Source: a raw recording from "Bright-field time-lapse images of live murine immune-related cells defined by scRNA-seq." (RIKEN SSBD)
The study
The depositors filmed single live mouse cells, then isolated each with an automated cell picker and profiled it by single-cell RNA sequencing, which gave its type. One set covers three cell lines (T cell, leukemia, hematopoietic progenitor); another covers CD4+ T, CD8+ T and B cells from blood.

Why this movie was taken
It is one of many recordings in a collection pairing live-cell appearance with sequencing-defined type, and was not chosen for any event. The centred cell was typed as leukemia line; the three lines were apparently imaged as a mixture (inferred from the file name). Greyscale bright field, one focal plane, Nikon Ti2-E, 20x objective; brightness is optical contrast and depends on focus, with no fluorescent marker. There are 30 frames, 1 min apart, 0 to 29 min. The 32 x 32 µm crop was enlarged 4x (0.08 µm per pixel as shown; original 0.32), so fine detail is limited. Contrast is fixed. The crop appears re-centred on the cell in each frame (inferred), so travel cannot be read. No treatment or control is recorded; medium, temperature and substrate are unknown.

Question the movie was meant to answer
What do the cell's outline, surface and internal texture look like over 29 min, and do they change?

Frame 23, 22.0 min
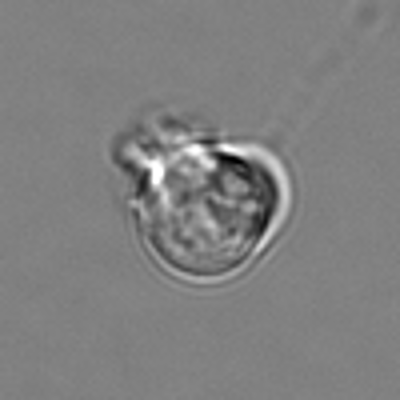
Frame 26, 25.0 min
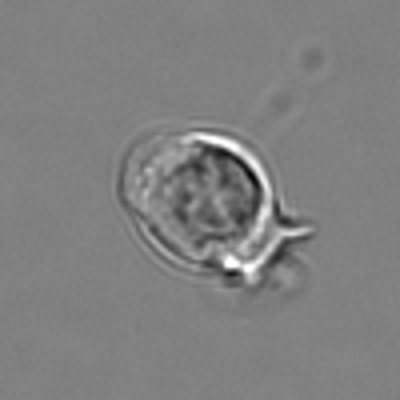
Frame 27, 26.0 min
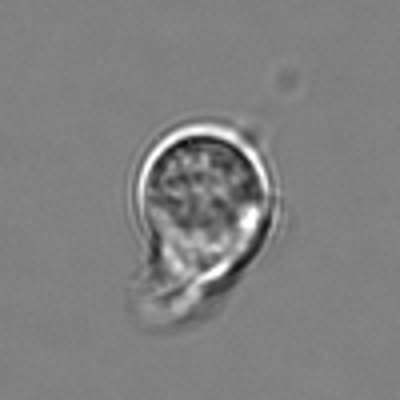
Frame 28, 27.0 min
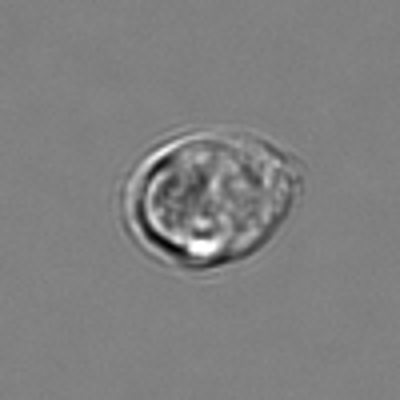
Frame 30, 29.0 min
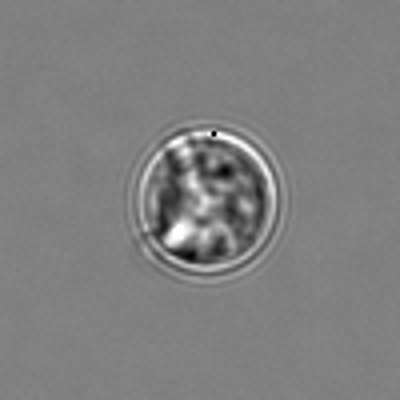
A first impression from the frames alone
The fastest return step comes when the fibre is nearly at its shortest, unlike a simple stretched spring. Seen: the cell goes back slowly and unevenly (about 1.5-4 µm per minute, with a stall at 24 min) while the fibre is long. It then jumps 8-9 µm between 26 and 27 min, when its edge is only about 5 µm from the outer smudge, and covers another 3-4 µm before stopping over the anchor. Known: an elastic fibre pulls hardest when longest, whereas a membrane tether fed by a reservoir can pull with nearly constant force. Inference: the limit on return was probably grip at the ragged trailing pole (folds and veil at 26 min, gone at 27 min), and its release let a roughly constant or actively contractile pull act. Active crawling, or medium flow during the one-minute gap, could also explain the jump.

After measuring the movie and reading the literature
Tethered leukemia cell jumps back to its anchor
In one movie, a mouse leukemia cell that had wandered about 24 µm from a fixed spot, trailing a thin fibre attached there, crept slowly back for seven minutes and then covered most of the remaining distance within one minute; why it sped up is not known.

What is untested comes first: nobody imaged force, adhesion or membrane here, nothing was cut, and frames are a minute apart. The movement is measured; its cause is inferred from one jump by one cell, in 1 of 6 movies examined.

A mouse leukemia cell stays within 4 µm of one spot for 13 minutes. It then travels away, reaching 24 µm at 19 min, with a thin fibre running back to a smudge at the old resting place. From 19 min it comes back, slowly at first, then suddenly.

The crop follows the cell, so I recovered true travel by registering the faint background texture. All 29 frame pairs gave a clear peak, and the smudge, located separately, stayed fixed to about 0.1 µm in five frames. The claimed numbers hold: up to 3.9 µm per minute with one stall, then 8.0 µm between 26 and 27 min when the cell edge was 5 µm from the smudge, then 4.1 µm, ending 0.4 µm from the anchor. Three position measures give 7.7-8.4 µm for the jump. The earlier return predicts about 1 µm. Yet the cell moved just as fast on its way out (8.3-8.6 µm).

What moved it? Both final steps aim at the anchor within 11 degrees and the cell stops there. Protrusions led the outward steps (mean cosine 0.56) but not the homeward ones (-0.08), and at 26 min they pointed away. This favours a pull. Against it, at 27 min the protrusion points along the motion, so a late switch to crawling home remains a serious rival.

The proposed release of grip is plausible and no more. The folds at the far pole vanish with the jump, but equal losses of area at 4-5 and 11-12 min brought no jump, and area change does not track step size (rho -0.02). An earlier argument from the bright rim proved weak because the rim faces roughly upward in most of the movie. The link between fibre length and speed is not significant (rho -0.57, p 0.11). Only a spring with constant drag is disfavoured; a spring, constant-force tether or contractile fibre all remain possible.

Cropping to 32 µm hides neighbours, so flow cannot be checked. Re-centring and a stage jump are unlikely sources, because the smudge disappears just where the cell is predicted to cover it. Nothing was averaged.

None of five other movies shows a fibre-bound return, and the record is silent. The nearest paper opened shows T. cruzi returning as nanotubules are reabsorbed after flow stops. What is left as new is one self-moving leukemia cell doing something similar.

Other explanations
1. ACTIVE CRAWLING HOME (about 28%). For: 6-8.6 µm steps outward by the same cell and 8-15 µm steps in 4 of 5 other movies; protrusion points along the motion at 27 min. Against: protrusion pointed away at 26 min, no average lead by protrusions on the return, path aimed at the anchor and stopping on it.
2. MEDIUM FLOW (about 4%). For: cannot be tested, no full field. Against: a flow would have to point along the fibre and end at the anchor.
3. STAGE JUMP OR RE-CENTRING ARTEFACT (about 3%). For: the texture could belong to the camera. Against: smudge and texture agree to about 0.1 µm for five frames; a stage jump would leave the smudge beside the cell, yet it vanishes from its old position and is predicted under the cell.
4. FIBRE LOST AND NO RETURN. Excluded: positions at 13 and 29 min differ by 0.64 and -1.3 µm, peak 50.6 against 13.8.
5. SPRING WITH CONSTANT DRAG. Poor fit: 0.9-1.1 µm predicted, 8.0 observed. A spring with changing drag is not excluded.

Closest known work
NEAREST, PMC10032539 (opened): Trypanosoma cruzi dragged by flow stay attached by membrane nanotubules with anchoring pads and, when flow stops, return near the start as the nanotubule is reabsorbed. Same: fixed anchor, thin tether, return. Differs: a parasite, with external flow pulling and releasing it. LEFT AS NEW: one leukemia cell that moved out on its own, drew the fibre and came back with a late one-minute jump.
PMC8230032 (opened): review of neutrophil tethers; elastic then viscous, losing some ability to retract, though even long ones retract given time. Differs: rolling in flow or instrument pulling; passages read show no crawling cell jumping home.
PMC6863396 (opened): rapid rear retraction by feedback of membrane tension and RhoA; the rear moves forward, with no return along a fibre.
PMC3480409 (opened, searched for pulling or retraction, no match): NK cell nanotubes. PMC7018976 (opened): beaded nanotube model. PMC9786993, PMC11473597 (not opened, abstracts): migrasome reviews, retraction fibres left by migrating cells.

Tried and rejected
View-tool gain saturated the frames; own contrast stretching was used. Length-speed trend: not significant. Bright-rim polarity: biased by a nearly constant rim direction, demoted. Area loss as a marker of grip release: not specific. A first version of the a check script failed on syntax. Fibres in three other movies: only defocused blobs. Plate8_80 as a repeat: slow, fibre-less return. The black dot in the last frame is a value-0 spot in a rim reaching 255, probably a saturation wrap-around (inference).

